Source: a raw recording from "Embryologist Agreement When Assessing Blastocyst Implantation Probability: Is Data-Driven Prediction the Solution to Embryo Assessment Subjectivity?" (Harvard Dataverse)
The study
143 time-lapse recordings, each of one human IVF embryo. The deposit's spreadsheets show that embryologists and a model graded the videos for implantation probability, and three embryologists gave morphology scores. There are no treatment or control groups.

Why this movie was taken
It is one recording of the collection, made as material for grading and not chosen for any event; it may be uneventful. Its own grade and outcome are not given. One living embryo lies in a round microwell of a time-lapse incubator (EmbryoScope-type, inferred); the large ring is the well wall. Grey is label-free transmitted light at one focal plane, so parts out of focus may be missed. 476 frames, about 15 min apart, from 0.5 h to 119.3 h on the instrument's clock (zero inferred to be insemination); frame 100 = 25.3 h, 200 = 50.2 h, 300 = 75.3 h, 400 = 100.2 h. Insemination method, culture conditions and pixel size are unknown; no stimulus is recorded. The 645 source frames were resampled to even steps (nearest frame); a later part with no embryo in view was cut. Compressed, shrunk to 360 px, corner labels blanked, one fixed contrast, no registration; abrupt whole-field changes of position, focus or brightness are probably instrumental or from dish handling.

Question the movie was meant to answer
What can be seen of this embryo's development and appearance over the recording, and when do visible changes occur, as a basis for judging its implantation probability?

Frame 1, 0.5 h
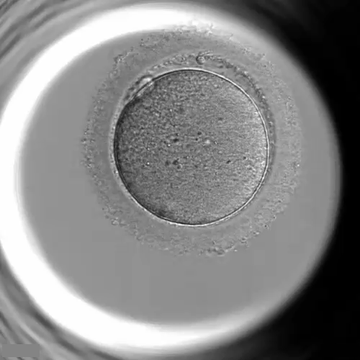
The system is a single human egg at the start of possible development: an oocyte filled with maternal mRNA, protein and mitochondria, enclosed in a glycoprotein coat, the zona pellucida. Normally, sperm entry sets off calcium oscillations that release the egg from metaphase II arrest. It then extrudes a second polar body, forms two pronuclei and cleaves without growing. The embryonic genome takes over mainly around the four- to eight-cell stage, and compaction and a fluid-filled blastocyst follow by about day five. The recording follows whether and when this embryo passes those steps, which graders use to judge implantation probability.

At present the cell is undivided, round and finely granular, with a few small dark inclusions near its centre and no visible pronuclei, as expected this early. The zona is thick, with a ragged outer edge probably carrying remnants of corona cells. A flattened body in the perivitelline space, against a slightly flattened stretch of egg surface, is probably the first polar body, which would mark a mature egg. Granular material lines other parts of that space. The absence of cumulus so soon after time zero suggests denudation for ICSI, but fertilization itself cannot yet be seen.

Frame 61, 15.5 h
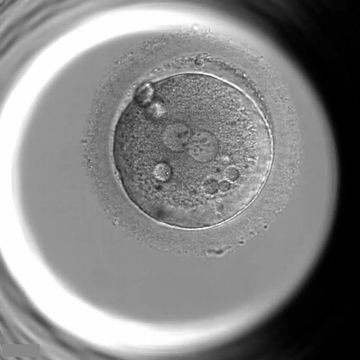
The egg has been activated and is now a two-pronuclear zygote, the normal sign of fertilization. Between 3 and 5.5 h a second body appeared beside the presumed first polar body; it is probably the second polar body, marking the end of meiosis II. One nuclear outline is faintly visible by 8 h and two by 10.5 h; the one forming nearest the polar bodies is probably maternal. The pronuclei enlarge and by 15.5 h lie in contact, probably drawn together by microtubules and dynein from the sperm aster. In one, the dark nucleolar precursor bodies have gathered toward the interface; in the other they remain more scattered.

Granular cytoplasm has withdrawn from part of the cortex, leaving a clear rim that suggests organelles are moving inward. Less typically, several round bodies, probably fluid-filled vacuoles, have enlarged since about 10 h. Large vacuoles can obstruct cleavage, but surface bodies out of focus cannot be excluded.

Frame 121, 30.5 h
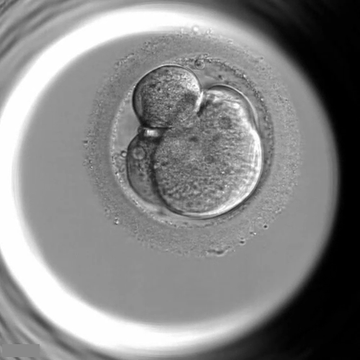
The zygote has finished its first cell cycle and cleaved, but the cytokinesis is irregular: at 30.5 h three cell bodies of unequal size are visible, one of them partly hidden. The pronuclei stayed side by side, and the nucleolar precursor bodies of both gathered at their interface, where chromatin clusters in human zygotes. Their outlines and these bodies faded between 25.3 and 25.8 h, marking entry into mitosis, and were gone by 26.0 h, while granular cytoplasm refilled the clear rim.

At 28.0 h a furrow cut in from opposite sides, and by 28.3 h it had split the egg into two overlapping daughters. The zygote therefore did not visibly divide straight into three. The surface of the larger-looking daughter then ruffled and briefly folded inward. From about 29.0 h the other daughter began to round up and left a vesicle-holding lobe beside it, the third body. That lobe may be a protrusion still joined to a daughter, or a third cell cut off by a second furrow within an hour or so. Only a true third cell would raise the concern attached to tripolar mitosis, which in other human embryos scatters chromosomes among daughters (PMC5575028).

The presumed vacuoles grew until about 24 h, then shrank; two persisted until the furrow formed, so they did not block cleavage.

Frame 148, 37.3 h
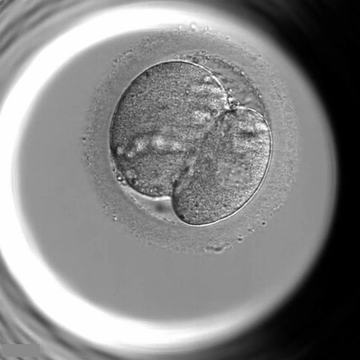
The embryo has settled into what looks like two large blastomeres in interphase, so the irregular first cytokinesis has ended as an apparent two-way division. The small rounded body broadened from 31.5 h and formed most of the larger blastomere by 32.8 h, while the vesicle-filled side lobe lost its separate outline. Probably that lobe was a transient protrusion, drawn back in as cortical tension relaxed. Fusion of a true third cell would look similar; such reverse cleavage was seen in about a quarter of biopsied blastocysts in one human series, without a difference in euploidy (PMC9356443). A third cell pressed flat is not excluded: a bright, vesicular seam still crosses the larger blastomere, perhaps trapped membrane or an intercellular gap.

Change was fast until about 34 h, then slow. Both blastomeres flattened against each other and the zona, as cells do when mitotic rounding ends. A smooth area with small dots, probably a nucleus with nucleolar precursors, became clear in the smaller blastomere by 36 h; a fainter one appeared in the larger around 34–35 h. Whether either holds extra nuclei is unresolved.

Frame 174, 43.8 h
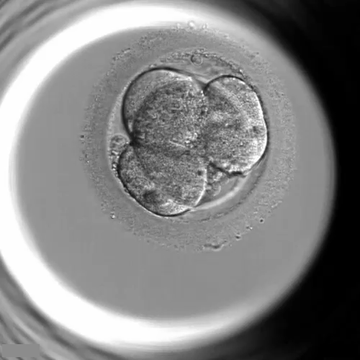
The embryo has completed its second round of cleavage and now has at least four blastomeres. By 38.3 h the nuclear area in the smaller blastomere had faded, probably as its envelope broke down for mitosis. By 39.5 h the cells were strongly deformed, with clear lobes and blebs at the surface, and by 40.5 h at least four cell bodies were separated. That is about 11–12 h after the first furrow, a normal second cycle. The near-synchronous split supports two blastomeres at 37.3 h, though a fifth, out-of-focus cell is not excluded.

The vesicular seam had gone by 40.5 h; its membrane was probably drawn into the new furrows or shed. Small vesicular bodies now fill the gap between the lower and right-hand blastomeres. They are probably cytoplasmic fragments, a modest loss. The blastomeres overlap, suggesting a three-dimensional packing. From 42.8 h they changed little and pressed together more broadly, consistent with interphase, but no nuclei are clear enough to count.

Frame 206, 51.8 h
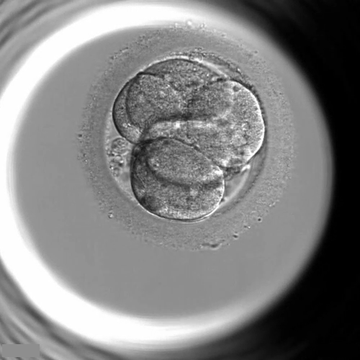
The embryo has entered its third round of cleavage and now has at least six blastomeres. Through 47.8 h the cells stayed in interphase, changing little apart from broader contacts between the lower and right-hand blastomeres. Change then became fast: by 50.5 h a further cell body filled the space under the zona at the top, and the lower blastomere had broadened, probably elongating on its spindle. By 51.8 h an oval cell overlaps the remaining lower body, so that blastomere has probably divided. The right-hand one extends far across the embryo and may be mid-division or two overlapping cells.

The four-cell stage lasted about 10 h, a normal cycle that fits a regular second division. The round seems staggered or unfinished, and overlap prevents a firm count of six, seven or eight. Fragments remain few, mainly in the left perivitelline space. In other human embryos major genome activation falls around now, but these frames cannot show transcription.

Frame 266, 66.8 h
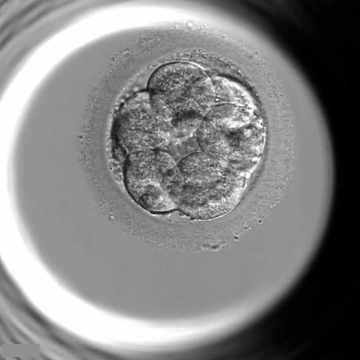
The embryo finished its third cleavage round, rested in a well-joined stage of about eight cells, and is now probably in its fourth round. By 54.3 h the broad right-hand cell and the overlapping lower bodies had resolved into at least seven rounded blastomeres, so the stagger at 51.8 h was brief.

From 56.8 to 61.8 h the cells stayed in place but flattened together until their inner borders were hard to follow. This suggests interphase with growing adhesion, probably E-cadherin-based, perhaps an early step toward compaction. The outer contour remained lobed, so compaction was not complete.

Change quickened from 64.3 h: new outlines appeared among the lower cells, and by 66.8 h the cells had rearranged with rounder borders around a central gap. Mitotic rounding would loosen contacts this way, about 12 h after the last round. Roughly nine or more cells are likely, but overlap prevents a firm count. The gap is probably intercellular space or an out-of-focus cell, not a blastocoel. A small round body at the lower left may be a fragment or vacuole.

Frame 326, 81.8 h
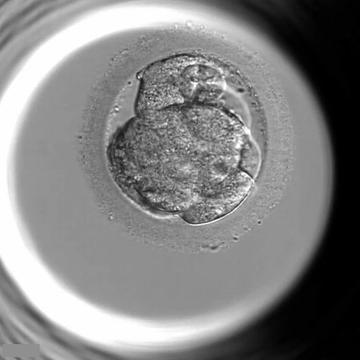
The embryo has drawn into a compacting morula, then let several cells come away from the main mass. The fourth cleavage round came first: by 71.8 h the blastomeres were more numerous, smaller and rounder with deep clefts, probably more than ten cells, though overlap prevents a count. Contacts then spread from 74.3 h, and by 76.8–77.0 h most borders had blurred and the mass had drawn away from the lower zona. In human embryos, actomyosin tension at the outer cell surfaces drives this pulling together, while E-cadherin holds the contacts.

Cells then stood apart one after another. From 77.8 to 78.8 h a body at the lower left and a broad cell at the lower right spread out to the zona; by 79.5 h the latter was a smaller, rounder cell beside a thin-walled clear bulge. From 80.0 h an upper lobe bulged from the mass, and by 80.8 h a sharp cleft set it apart; small round bodies lie on it at 81.8 h. The cells may have loosened for division, or never joined firmly and rolled into view as the mass shifted. In other human embryos, compaction that leaves or loses cells goes with fewer and poorer blastocysts (PMC9883889). No blastocoel is evident.

The small body noted at 66.8 h detached by 69.3 h, so it was probably a fragment.

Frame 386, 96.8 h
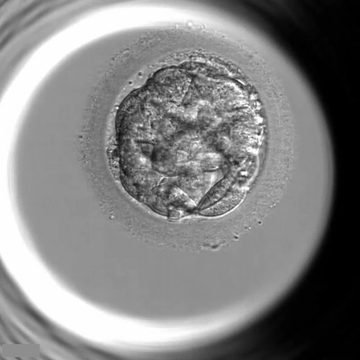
The embryo has completed compaction and is probably starting to cavitate, turning from morula into early blastocyst. The upper lobe at 81.8 h was mostly drawn into the mass by 84.3 h, and a granular body set apart at the lower left until 86.8 h was no longer distinct at 89.3 h. The exclusion noted at 81.8 h was therefore largely temporary, although a hidden cell is possible and small fragments remain outside at the lower edge.

The smooth morula changed little from 89.3 to 91.8 h. Then at 92.0 h a granular cell, or a large part of one, bulged from its lower right side, stood out as a rounded knob at 92.3–93.0 h, and by 94.0 h had spread back along the rim as a flattened layer. It may have rounded for division or been squeezed outward by the mass; its spreading fits an outer cell becoming trophectoderm. Angular cell borders reappeared by 94.3 h, and by 96.8 h clear, wedge-shaped pockets separated cells, one beside a thin, stretched cell.

In other mammalian embryos, outer cells seal with tight junctions and pump sodium inward, so water follows and opens such pockets. General loosening for division is less likely, because these cells are angular rather than rounded. No single large blastocoel, zona thinning or distinct inner cell mass is evident yet.

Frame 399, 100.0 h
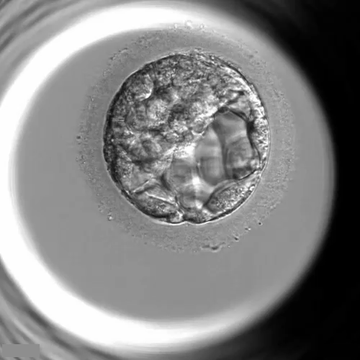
The embryo is now an early blastocyst: a single dominant blastocoel has opened, confirming the cavitation suspected at 96.8 h. It grew from the pocket beside the thin, stretched cell, was clearly enlarged by 97.3 h, and then widened without visible collapse, reaching roughly a quarter to a third of this section by 100 h. This steady growth implies an outer layer sealed well enough to hold fluid, probably driven by Na⁺/K⁺-ATPase and water flow. In mouse embryos, small pockets drain into one dominant lumen; something similar is plausible here, but coalescence is not resolved.

As fluid accumulated, the lobed outline became smooth and the embryo spread to meet the zona, mostly closing the perivitelline space by 98.5–100 h. Cells bounding the cavity are presumptive trophectoderm, and bands across it are probably wall cells out of focus. The stretched lower cell looks plumper by 100 h, perhaps rounding for division. The remaining cells form a broad mass opposite the cavity, without a distinct inner cell mass or clear zona thinning yet.

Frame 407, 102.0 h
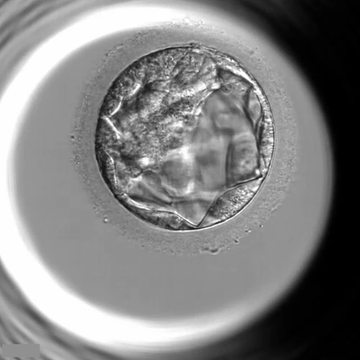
The embryo is expanding as a blastocyst, pumping fluid in faster than its wall leaks. The blastocoel widened steadily without collapse and now fills roughly half of this section, while the embryo's diameter rose about 7–8%, or some 20–25% in volume if it is near-spherical. The zona is now stretching outward and looks slightly thinner, its first clear thinning, probably from internal pressure.

The wall cells flatten as they are stretched. The notch in the lower rim smoothed out by about 101 h, and the cavity now reaches a sharp corner between two presumptive trophectoderm cells, probably where a tight junction seals them. The plump lower cell became a flatter wedge without dividing, so the 100 h suggestion of mitotic rounding is not supported. A lower-left pocket grew from 100.8 h, and its partition became indistinct by 102 h, consistent with merging into the main lumen. New clefts on the left suggest fluid is separating wall cells from the inner mass, which remains broad and not yet a compact inner cell mass.

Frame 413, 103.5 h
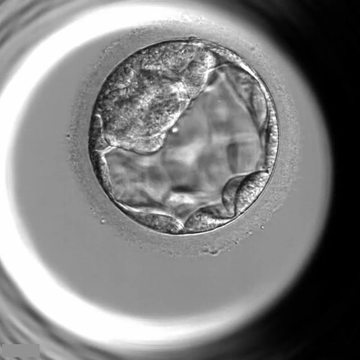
The embryo is now sorting into its two main parts: a distinct inner cell mass against one side, facing a cavity lined by stretched presumptive trophectoderm. At 102.3 h the mass still had a ragged border; from 102.5 h it shows a smooth, continuous edge. A change in focus or tilt may explain part of that abrupt step. The mass stayed joined to the lower-left wall by thin strands until 103.0 h, and by 103.3 h these were gone and the cavity had opened beneath it. Fluid pressure probably peeled weak contacts apart while adhesion and cortical tension kept the inner cells together.

Pumping still outpaces leakage: diameter rose about another 6%, or 19% in volume, and the zona thinned further without collapse.

The lower-right wall wedge changed fastest after 102.5 h, becoming two domed granular cells with a clear, thin-walled fold between them by 103.3 h. Division is plausible, but no spindle or furrow is resolved, and a neighbour moving into focus would look similar.

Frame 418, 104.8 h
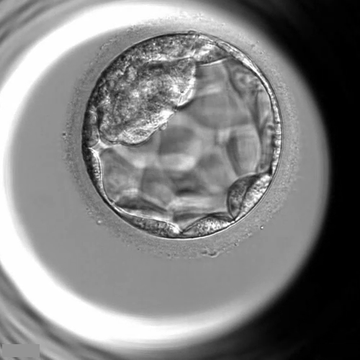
The blastocyst is still expanding, and its inner cell mass is separating further from the wall. Diameter rose another 5% or so, roughly 15% in volume, with slight further zona thinning and no collapse, so the trophectoderm seal is holding under rising tension.

The fastest change came between 103.8 and 104.3 h. The mass's upper-right end, previously broad against the wall, took on a steep free edge as cavity opened beside it, leaving a thin link to the upper wall. Fluid and wall stretch probably peeled this contact away while adhesion kept the inner cells together. The abruptness means a tilt or focus shift may contribute. The mass now looks narrower but remains attached along its outer side and tethered at the left wall. No cell loss is evident.

Polygonal outlines across the cavity are clearer, probably out-of-focus trophectoderm cells stretched into a sheet. The lower-right pair stayed paired and its lower neighbour flattened, with no new furrow, so division there remains unproven.

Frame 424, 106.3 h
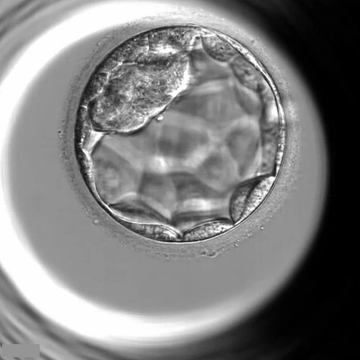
The blastocyst is still expanding, and its inner cell mass is becoming distinguishable from the trophectoderm that covers it. From 105.8 h, a boundary sharpens along the outer side of the mass, and by 106.3 h a band with several cell borders lies between the mass and the zona. This band is probably polar trophectoderm, so part of the broad mass described earlier was likely wall rather than inner cells. The mass itself now has a smoother, more compact oval outline, consistent with strong adhesion among its cells, although a small focus shift could also sharpen these borders.

Diameter rose another 5%, roughly 17% in volume, and the zona thinned slightly without collapse. The left tether was drawn into a wider, clear fold, probably by wall stretch. At the upper wall, a long, flat cell profile gave way to a domed granular one from 105.8 h; rounding or a change in plane could explain this, and no division is resolved. A small bead remains on the mass's free surface, probably a bleb or fragment. The lower-right pair is unchanged.

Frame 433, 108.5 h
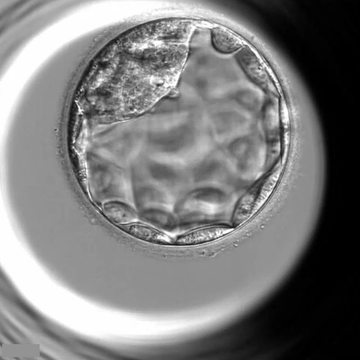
The blastocyst is still expanding, with its trophectoderm seal holding. Diameter rose about 5%, or 15–17% in volume, a little more slowly than before, and the zona thinned slightly with no collapse.

The stretched wall is increasingly scalloped, probably as thin cell margins spread while the thicker, nucleus-bearing parts bulge into the cavity. The lower-right pair flattened without a new furrow. The upper domed cell is now set off from the inner cell mass by a thin, clear stretch of wall. At the lower left, a small oval cell profile emerged beside the long, flat one between 107.0 and 107.5 h; division or a shift in plane could explain it.

The inner cell mass stays cohesive, but its cavity-facing edge became straighter and its lower end tapered toward the left wall from 107.5 h, probably pulled by wall stretch. Its border with the presumed polar trophectoderm blurred, so the sharp separation and compact oval described at 106.3 h depended partly on focus or tilt. The bead persists as a broader bump, still consistent with a bleb or fragment.

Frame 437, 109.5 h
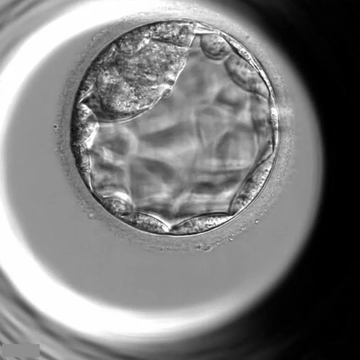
The blastocyst has reversed its expansion for the first time, in a brief, partial contraction. Diameter fell about 7–8% between 108.5 and 109.0 h, roughly 20% in volume. It then regained about 2% by 109.5 h, suggesting that pumping again exceeds leakage. The zona recoiled and thickened with the shrinkage, as expected of an elastic coat losing internal pressure, while most of the wall stayed against it. Fluid probably escaped through briefly loosened trophectoderm junctions, perhaps from overstretching, actomyosin contraction or a dividing cell, but no breach is visible. In other human embryos, collapse is usually scored when half or more of the wall leaves the zona, and it goes with lower pregnancy rates (PMC10546075). This event is far milder, but such mild shrinkage is not clearly harmless: one series scoring contractions by area change found lower implantation among embryos that contracted (PMC6993166).

As tension dropped, wall cells at the upper right and left became plumper and bulged inward, while the lower-right pair came to look like one thick cell, so its division remains unproven. The inner cell mass regained a rounder lower end and a clearer border with the presumed polar trophectoderm, probably from released stretch plus some tilt or focus shift.

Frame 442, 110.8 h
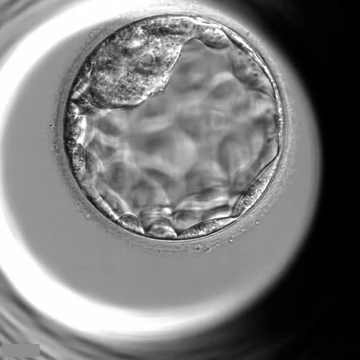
The blastocyst has resealed and pumped itself back up, so the contraction at 109.0 h was short-lived. Diameter rose about 5–6% from 109.5 h, roughly 17% in volume, restoring about its 108.5 h size while the zona thinned again. Recovery within two hours suggests a brief leak rather than lasting damage, with ion pumping and inward water flow still strong.

As tension returned, the plump upper-right wall cells flattened and the left bulge became thinner, supporting the view that their swelling was elastic recoil. The inner cell mass stayed cohesive, but its outer border blurred again and its upper end now runs into the wall in a smooth curve.

At the lower wall, a long, flat cell profile was replaced between 109.8 and 110.0 h by two small domed cells, which persisted side by side. They could be daughters of a trophectoderm division, but the neighbouring oval cell and inner mass also changed appearance then, so a tilt or focus shift is at least as likely.

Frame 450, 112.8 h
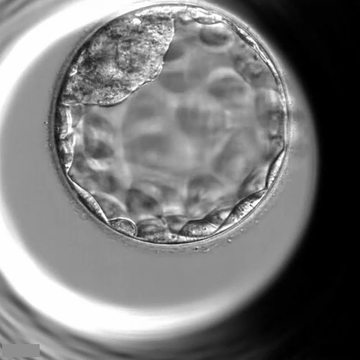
The blastocyst is expanding beyond its size before the contraction. Its diameter rose about 6% from 110.8 h, roughly 18–20% in volume, and the zona thinned again without collapse or visible breach. The wall therefore resealed well enough to bear higher tension than before the leak. Across the lower half, the stretched wall is more strongly scalloped, with thick cell bodies joined by thin margins.

The inner cell mass changed most. At 111.5 h a lobe creased off its lower end, but the edge was smooth again by 112.0 h, so no cells visibly separated. By 112.5 h the mass lay broadly against the left wall, replacing the earlier strands and clear gaps, and its upper end had become a steep free edge. Wall stretch and cell rearrangement may contribute, but the domed upper cell and lower wall cells changed appearance too, suggesting a slight roll or focus shift.

The paired lower domed cells seen at 110.8 h did not persist as a pair, which weakens the division interpretation.

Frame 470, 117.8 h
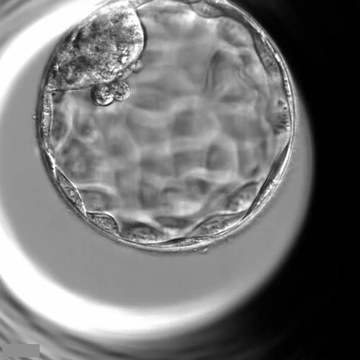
The blastocyst is now fully expanded, but it got there through another leak and refill. Diameter rose about 6% from 112.8 to 115.0 h, roughly 19% in volume. It then shrank in two quick steps, at 115.3 and 116.0 h, losing about 3–5% in diameter, or some 10–14% in volume, by 116.3 h. Refilling passed the earlier peak by 117.3 h, leaving a net gain of about 8% in diameter, or a quarter in volume, at 117.8 h. This second contraction was milder than that at 109.0 h and the wall stayed on the zona, so tight junctions probably loosened briefly under high tension and resealed; no breach is visible. The zona is thinner, with no hatching visible, although the top is cut off. The wall is paying by stretching: left-wall cells flattened into a thin strip and the lower-right wall thinned. The net of polygonal outlines across the cavity suggests a continuous sheet of many cells.

The inner cell mass became rounder and smoother by 114.5 h, consistent with strong adhesion, and remains broadly attached. Between 117.3 and 117.8 h, two round, vesicular bodies appeared on its cavity-facing surface, beside smaller beads. They are probably extruded, perhaps dying, cells or large blebs; apoptosis occurs in other human blastocysts of this age. Recent daughter cells, or older debris rolling into focus, remain possible.

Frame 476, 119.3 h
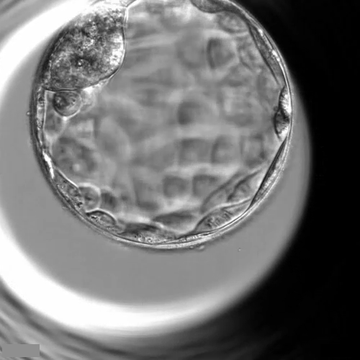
The blastocyst ends the recording fully expanded, after one more small leak and refill. At 118.0 h the wall drew inward along nearly all of its visible edge, by about 2–3% in diameter or 5–8% in volume; by 119.0 h it had refilled past its earlier size, for a net gain of only 1–2%. Pumping therefore still outpaces leakage overall, but the wall repeatedly gives way slightly at this size. There is no full collapse or visible hatching.

The round bodies beneath the inner cell mass proved mobile. They moved apart at 118.0 h, as the wall contracted, and had largely left focus by 118.5 h; from 119.0 h a single round, vesicular body lay in the angle between the mass and left wall. It may be one of them or another. This mobility favours loosely attached extruded cells or large blebs over recent daughters integrated into the mass, but death is not demonstrated, and the contraction itself may have shifted them. The mass stayed cohesive and smooth-edged; its narrower profile could reflect tighter packing or a slight roll.

At the right wall, a dark domed cell appeared by 118.3 h, and by 119.0 h two domes lay side by side there. Trophectoderm division is plausible, but no furrow is resolved. At the lower left, a broad dome gave way to two smaller profiles only in the last frame, so division there is untested.

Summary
A human egg cleaves on maternal stores, then compacts and builds a fluid-pumping epithelium around an inner cell mass. This egg formed a presumed second polar body by 5.5 h and two pronuclei by 10.5 h, which had gone by 26 h. A furrow split it in two at 28.0–28.3 h, but the cytokinesis was irregular, looking three-celled at 30.5 h before settling into two apparent blastomeres by 37.3 h. Later rounds gave at least four cells by 40.5 h, roughly eight by 54–62 h and probably more than ten by 71.8 h.

Contacts spread from 74.3 h, probably through cortical tension and adhesion. Several cells stood apart from 77.8 h, were mostly drawn back, and a smooth morula stood by 89.3–91.8 h; one knob bulged out and flattened back at 92–94 h. Clear pockets at 96.8 h became one dominant blastocoel by 100 h, and an inner cell mass was distinct by 102.5 h. Ion pumping and water flow probably drove expansion: diameter rose about 43% from 102.0 to 119.3 h, roughly a threefold volume gain, while the zona thinned. Three partial contractions, at 109.0, 115.3–116.3 and 118.0 h, were each refilled within about two hours. No hatching was visible.

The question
The movie answers the descriptive question clearly for the main stages and only partly for finer features. Favourable signs are two pronuclei (15.5 h), few fragments (51.8 h), blastocoel formation by 100 h, a cohesive inner cell mass (108.5 h) and full expansion (119.3 h), with many outlines suggesting a continuous trophectoderm. Less favourable or uncertain signs are the irregular first cleavage (28–33 h), temporarily excluded cells (81.8 h), the repeated small contractions (109–118 h) and round bodies beside the inner cell mass (117.8–119.3 h). Overlap and the single focal plane prevent exact cell counts. Overall the appearance supports a good morphological grade, but implantation probability is not measurable here: the movie shows neither chromosomes nor the outcome.

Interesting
First, a vesicle-filled lobe arose beside one daughter from about 29 h, after a two-way furrow, and lost its outline by 32.8 h. It could be a retracted protrusion or a fused third cell, which might leave extra nuclei. I favour retraction with moderate confidence. Membrane and chromatin imaging in donated embryos, with single-cell ploidy tests, would separate them.

Second, the blastocyst lost about 20% of its volume within half an hour at 109.0 h, then about 10–14% at 115.3–116.3 h and 5–8% at 118.0 h, regaining it each time. Transient junctional leaks that resealed are likely, though their trigger is unknown. Tracer dye, pressure measurement and live imaging of junctions, myosin and mitosis could test this.

Third, round vesicular bodies appeared by the inner cell mass at 117.3–117.8 h and moved as the wall contracted. They may be extruded cells, perhaps abnormal ones being eliminated, or large blebs; older debris remains possible. Confidence is low to moderate. Multi-plane imaging with nuclear and caspase markers, then sequencing of any bodies containing DNA, would help.

